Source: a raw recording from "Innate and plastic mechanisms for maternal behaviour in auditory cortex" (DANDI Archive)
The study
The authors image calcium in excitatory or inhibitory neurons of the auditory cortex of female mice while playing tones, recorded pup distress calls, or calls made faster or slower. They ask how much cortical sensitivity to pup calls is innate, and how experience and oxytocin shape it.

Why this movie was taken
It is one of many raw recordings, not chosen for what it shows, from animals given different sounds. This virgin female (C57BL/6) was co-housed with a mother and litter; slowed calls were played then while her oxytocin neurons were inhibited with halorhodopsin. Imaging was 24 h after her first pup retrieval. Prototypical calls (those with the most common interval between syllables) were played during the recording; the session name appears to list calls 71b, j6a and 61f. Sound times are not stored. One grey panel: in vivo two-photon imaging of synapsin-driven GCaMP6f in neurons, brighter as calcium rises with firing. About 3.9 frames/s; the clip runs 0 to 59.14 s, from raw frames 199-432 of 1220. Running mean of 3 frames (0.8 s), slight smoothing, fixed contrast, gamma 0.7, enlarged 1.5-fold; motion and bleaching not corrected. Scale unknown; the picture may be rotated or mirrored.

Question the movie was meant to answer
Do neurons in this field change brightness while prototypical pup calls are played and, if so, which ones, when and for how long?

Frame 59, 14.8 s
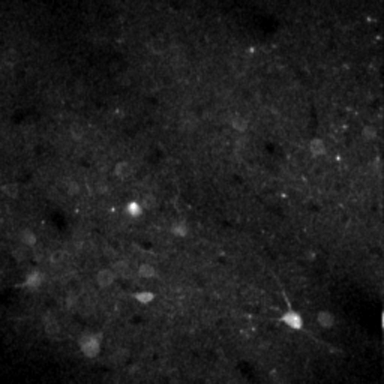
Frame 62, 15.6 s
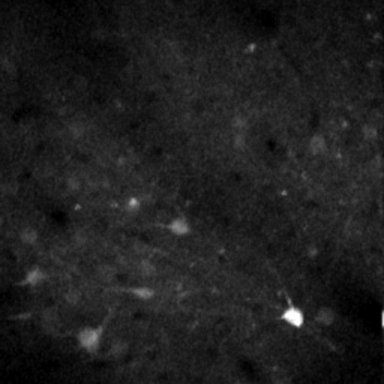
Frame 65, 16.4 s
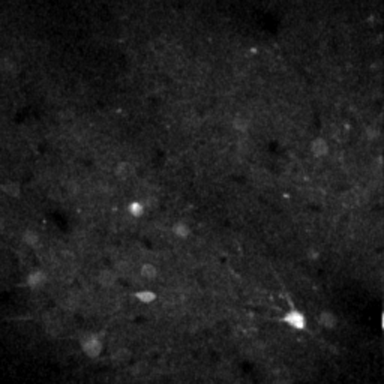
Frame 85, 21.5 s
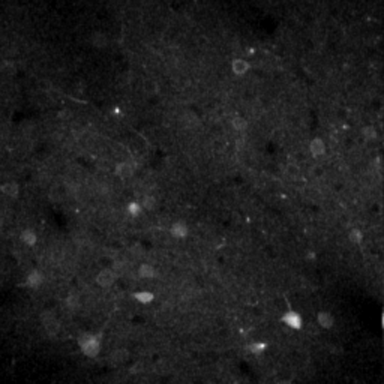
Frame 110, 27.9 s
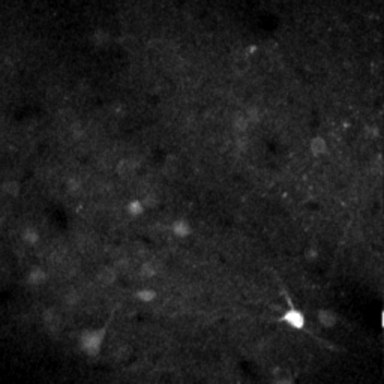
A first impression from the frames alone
Angular neuron's bursts cluster around brain movements, so it may track the animal's movement or arousal rather than sound. The notes treat movement mainly as a nuisance. Yet four of the five bursts (near 15, 27, 35 and 44.5 s) fall within about a second or so of a tissue shift (about 15.6, 27.9, 34.3-34.8, and a slight one near 43.8 s). Dendrites or soma were already rising before the shift near 15 and 27 s, so a change of depth is not the whole explanation. Exceptions are the burst near 1 s, with no noted movement, and the shifts near 31.7 and 55 s, with no new burst. Movement and arousal are known to alter auditory cortical firing. A movement-linked cell, or an animal moving in response to calls, could look like a call responder. The link itself is inference from few events.

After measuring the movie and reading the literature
Neuron's bursts and brain shifts: link unproven
One auditory cortex neuron of a mouse hearing pup calls had five real calcium bursts, of which three of five began near a small brain shift, but shifts were so frequent that about two of five would be expected by chance, so a link to movement is not shown.

A neuron that fires when the animal moves could be mistaken for one that hears pup calls. The first reader saw four of five bursts of one bright angular neuron close to tissue shifts.

First, what is missing. Arousal and sound cannot be tested: the record lists no sound times, face video or pupil size. The full recording was not available. And the clustering itself is not beyond chance in this clip: three of five bursts began within 1.5 s of a shift, against 2.3 expected (p = 0.43). With displaced frames masked, neither dendrite nor soma follows displacement (p = 0.17 and 0.31).

The bursts are real. All five survive that masking. Two of five clearly begin in still tissue: before the shift starting at 15.1 s the soma doubles and the dendrite rises six-fold, and before that at 27.9 s the soma again doubles and the dendrite rises nearly nine-fold, while quiet neighbours do not brighten. Frame averaging blurs by only about a quarter of a second.

Depth matters during shifts. Quiet blurred somata brighten up to 1.75-fold, so the soma peaks at 15.6 and 34.6 s are partly artefact.

Shifts are frequent: twelve in 59 s, of which four had a dendrite burst within 1.5 s. The list given omitted two of the seven largest.

Evidence against my reading exists. Without correction, the cell's rise rate follows displacement better than in any circular shift, though quiet cells do so more strongly. The same cell in rec_15981219, the one opened movie that can test it, had three of four dendrite bursts just after large shifts, and its masked dendrite correlation holds (p = 0.005); its soma does not (one of four). Pooled, six of nine dendrite bursts lie near large shifts against about 2.4 (nominal p 0.007 or less), with threshold, window and pooling chosen after looking. Whether bursts lead or lag depends on how onset is defined.

I commit to real bursts of unknown trigger, near shifts mostly by coincidence, at about 52%; a movement or arousal link at about 25%; sound driving both at about 15%.

The nearest paper I opened, PMC13326863, finds 6.3% of auditory cortex cells modulated by spontaneous whisking, and sounds that trigger whisking. Running-linked activity (PMC10499203) and depth artefacts (PMC7318612) are also known. Only the pup-call setting would be new. The source paper could not be opened. The caution is sound; the claim about this one cell is undecided.

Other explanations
1. Movement or arousal coupling, as proposed: about 25%. For: the pooled excess (6 of 9) and the masked dendrite result in rec_15981219; 2 of 5 rises precede the shift by about 1 s. Against: chance level and non-significant masked test in the main clip; mixed order. Displacement stands in for body movement; arousal was never measured.

2. Sound drives both the cell and a movement: about 15%. For: sound-triggered movements are published (PMC13326863) and calls were played. Against: nothing decisive; no sound times, so untested. Displacement shows no strong common period across 6 movies.

3. Sound response of the cell, movement irrelevant and now shown to be the trigger: about 5%; untested for the same reason.

4. Pure focus artefact: about 2%. Against: 5 of 5 bursts survive masking, and 2 of 5 rise before displacement. It does add to soma peaks at 15.6 and 34.6 s.

5. Tissue moved by the activity itself or by blood flow: about 1%; no evidence either way.

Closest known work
PMC13326863 (opened), nearest: two-photon imaging of mouse auditory cortex layer 2/3; 399 of 6,359 neurons (6.3%) modulated by spontaneous whisking that goes with body twitches, and tones themselves trigger whisking. Same: a few cells tied to brief movement, with sound as a confound. Differs: whiskers, wheel and pupil measured; tones, not pup calls. Left as new if the link were true: only the pup-call, newly retrieving setting.

PMC10499203 (opened): ongoing auditory cortex activity rises with running in many cells; it cites others who found suppression. Differs: locomotion measured.

PMC7318612 (opened): axial shifts alter brightness and the apparent correlation with running. Same confound; differs: synapses in visual cortex.

PMC8387235 (opened): related maternal study with auditory cortex photometry; does not bear on movement in the passages read.

PMC9905016 (not opened, abstract): sound-evoked visual cortex activity predicted by small body movements.

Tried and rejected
Library phase correlation failed on an option and was replaced. The uncorrected soma correlation was rejected as proof, because quiet blurred somata score higher. The angular cell is not special: the spindle-shaped cell correlates more strongly in both clips (0.56, 0.63) and still does after depth regression (p = 0.005 in both), but not after masking (p = 0.20, 0.47), and it dims in shifts and rebounds, so depth may explain it. Triangular cell: significant in rec_15981219 (p = 0.005) but not here. Seven other cells pooled: 9 of 24 onsets near shifts above 1 px against 11.9 here; 31 of 39 against 25.6 (p = 0.014) in rec_15981219, with many small depth-like onsets. Defining onset as start or 20% of rise flips the bursts from leading to lagging, so no lead or lag is claimed for the set. Processing: the 3-frame running mean blurs by about 0.26 s each way and cannot make rises that lead by 0.8-1.5 s; the 233-frame excerpt limits events to five; the display ceiling flattens soma peaks; the first burst may start before the clip.

